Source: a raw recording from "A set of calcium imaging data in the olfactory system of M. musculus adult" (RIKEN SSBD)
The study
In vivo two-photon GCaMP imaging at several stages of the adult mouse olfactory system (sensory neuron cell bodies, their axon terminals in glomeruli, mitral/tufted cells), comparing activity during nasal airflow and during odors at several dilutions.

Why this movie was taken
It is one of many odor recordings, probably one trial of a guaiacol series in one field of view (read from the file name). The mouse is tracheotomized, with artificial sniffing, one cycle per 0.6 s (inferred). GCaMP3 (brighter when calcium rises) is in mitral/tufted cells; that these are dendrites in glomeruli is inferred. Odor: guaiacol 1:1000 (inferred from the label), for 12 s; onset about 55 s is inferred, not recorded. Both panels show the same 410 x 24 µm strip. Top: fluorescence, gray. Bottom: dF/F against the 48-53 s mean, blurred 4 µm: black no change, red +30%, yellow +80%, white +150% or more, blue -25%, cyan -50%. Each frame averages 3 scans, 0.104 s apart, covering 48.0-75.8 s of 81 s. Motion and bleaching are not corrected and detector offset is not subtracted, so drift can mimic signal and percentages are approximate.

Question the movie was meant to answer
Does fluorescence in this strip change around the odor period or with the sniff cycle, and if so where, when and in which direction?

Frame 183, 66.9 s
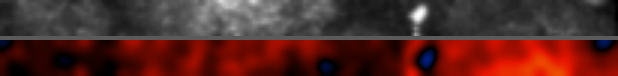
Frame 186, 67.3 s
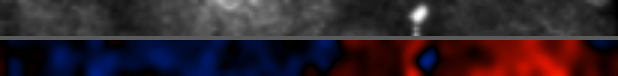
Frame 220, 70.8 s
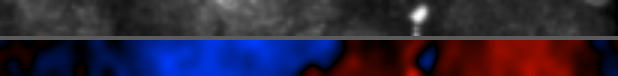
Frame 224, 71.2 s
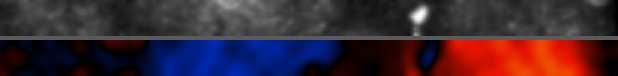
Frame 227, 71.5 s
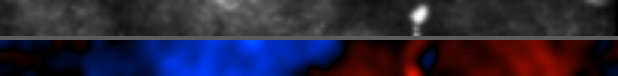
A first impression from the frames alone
Sniff pulses almost vanish just after odor, then regrow in a glomerulus that hardly followed airflow before. Seen: the tufts miss a pulse near 66.9 s and show almost no rhythm until about 68 s. They then pulse on the 0.6 s schedule, reaching about 31% at 71.2 s and still about 19-21% at 73.6-75.4 s. Before odor the region stayed within about 7%. Known: renewed GCaMP3 rises need new calcium entry, so slow clearance cannot produce them. Inference: simple wash-out should give the largest pulses first and then decay, not a gap, a maximum some 4 s later and then decay. Candidates are sensory neurons recovering from adaptation while guaiacol traces remain, airflow sensitivity unmasked by the odor, or short-lived inhibition just after offset.

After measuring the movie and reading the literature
Sniff pulses drop out after odor, return enlarged
In one smell-driven cluster of brain-cell dendrites in one mouse, sniff-by-sniff pulses dropped to background for about two sniffs after a smell ended and then came back four to five times larger than before the smell, in all four repeat trials; the cause is untested.

The deciding tests could not be run: no vapor trace, no odor-free valve switch, no other dilution and no sensory-terminal recording. The event is well measured; its cause is not.

Glomeruli are relay stations where each sniff brings a pulse of input from the nose. The strip contains one that pulses with clean artificial airflow (M) and two that respond strongly to guaiacol (L, R). Does R really drop out after odor and then pulse more than before?

It does, in 4 of 4 trials of this one glomerulus in one mouse. In the main movie the odor pulses end near 66.5 s, about two sniffs pass with almost no pulse, and pulses then return on the 0.6 s schedule. The other three trials repeat this relative to their own last odor pulse. Amplitude is 0.08-0.09 before odor and 0.36-0.42 afterwards; no post-odor window overlaps any pre-odor one. The colour panel shows smaller percentages but a similar ratio.

Two parts of the description must be narrowed. The gap is a drop to the pre-odor level or noise, not shown to lie below it (4/4). A peak followed by decay holds in 1 of 4 trials; the others are level within error, with a 5-19% fall late in all four.

The gap is not stopped airflow, because M keeps pulsing, nor masking, because inserted half-size pulses are detected. Motion is about 0.3 µm or less. Scan averaging is the same before and after odor.

What drives the enlarged pulses is open. L, also odor-driven, regrows in 0 of 4, which fits a faint remaining odor reaching only the more sensitive glomerulus. R peaks later than during odor, as weak odor would make it, but also at about its own pre-odor airflow phase. Against concurrent M the lag does not keep growing, so phase does not demonstrate falling vapor.

I favour trace guaiacol plus recovery from adaptation or brief inhibition (about 50%). Against it, pulses hardly decline in 3 trials, and PMC4585128 finds habituation lasting minutes. Enhanced airflow sensitivity (20%), release from inhibition while M is depressed (18%) and an olfactometer leak (10%) remain.

The nearest paper opened, PMC6597857, attributes small transients just after odor to incomplete clearance. New here is the two-sniff drop followed by sustained enlarged pulses. The source paper and the 2013 'afterimage' paper could not be read and may contain it.

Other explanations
1. Airflow (mechanosensory) sensitivity of R enhanced after odor, about 20%. For: post-odor phase (79-96 ms at 3-5 s) overlaps R's own pre-odor phase (78-99 ms, error about 16-21 ms on the R-M difference) in 4/4, at 4-5x amplitude, and is sustained. Against: the pre-odor phase is imprecise and weak trace odor could share it; no odor-free test.
2. Network release after offset (loss of lateral or feedback inhibition), about 18%. For: M mean fluorescence is 20-26% below baseline and its sniff amplitude falls from about 0.29-0.33 to 0.08-0.13 at 3-5 s while R grows. Against: M partly recovers later without a matching loss of R in 11, 13, 14; L shows no rebound. M and L undershoot may include bleaching or focus drift, uncorrected.
3. Second or slow vapor release by the olfactometer, about 10%. Fits identical timing in all trials; cannot be excluded; a roughly level train for 7 s fits a slow leak better than a pulse.
4. Missing airflow cycle, motion, bleaching or display artefact, about 2%: contradicted by M's pulses, small shift and the insertion test.

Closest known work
Nearest opened: PMC6597857 (passages): artificial inhalation, mitral/tufted GCaMP6f; small transients immediately after odor are put down to incomplete odorant clearance. Same: sniff-linked post-odor transient. Left as new: about two sniffs at background level, then sustained enlarged pulses in one glomerulus, 4/4 trials.
Patterson, Lagier and Carleton 2013, PMC3761593 (title only, in a reference list; not in the open collection): odor 'afterimage' in the bulb; a gap and regrowth could not be checked, so it may already contain this.
PMC3578271 (opened): OFF responses in juxtaglomerular cells (3%) and glomerular regions (2%). Same: activity at offset. Differs: transient; no sniff-locked regrowth in the passages read.
PMC6397952 (opened): some mitral/tufted cells respond to concentration decrements. Differs: sniff-to-sniff spike change; no post-odor regrowth in the passages read.
PMC8474650 (opened): mitral/tufted adaptation; cites substantial receptor-neuron recovery with a 6 s delay. Supports the time scale only.
PMC4585128 (opened): after 30 s odor, responses stay reduced (70% at 1 min) and recover by 6 min; much slower, which speaks against full recovery from adaptation within seconds.
PMC4672005, PMC7378796 and PMC13116878 (opened): odor intensity and adaptation, sniff-locking, airflow-driven basal activity; no post-odor gap in the passages read.

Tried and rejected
Missing airflow cycle: rejected, M pulses through the gap 4/4. Masking by the decaying tail: rejected by deconvolution and inserted pulses. Gap deeper than the pre-odor rhythm: not supported, R gap inside the pre-odor range 4/4; the same is true or borderline for L. Spill-over from M: rejected, different phase, opposite amplitude trend, little pulsing in the region between. Motion: small shifts, near-flat soma. Return of rhythm in every odor-driven region: rejected, L 0/4. Peak then decay as a rule: 1 of 4. Phase drifting steadily as vapor falls: not supported against concurrent M. Other dilutions: not accessible. Absolute percentages: gray and colour disagree by about 2.5x.

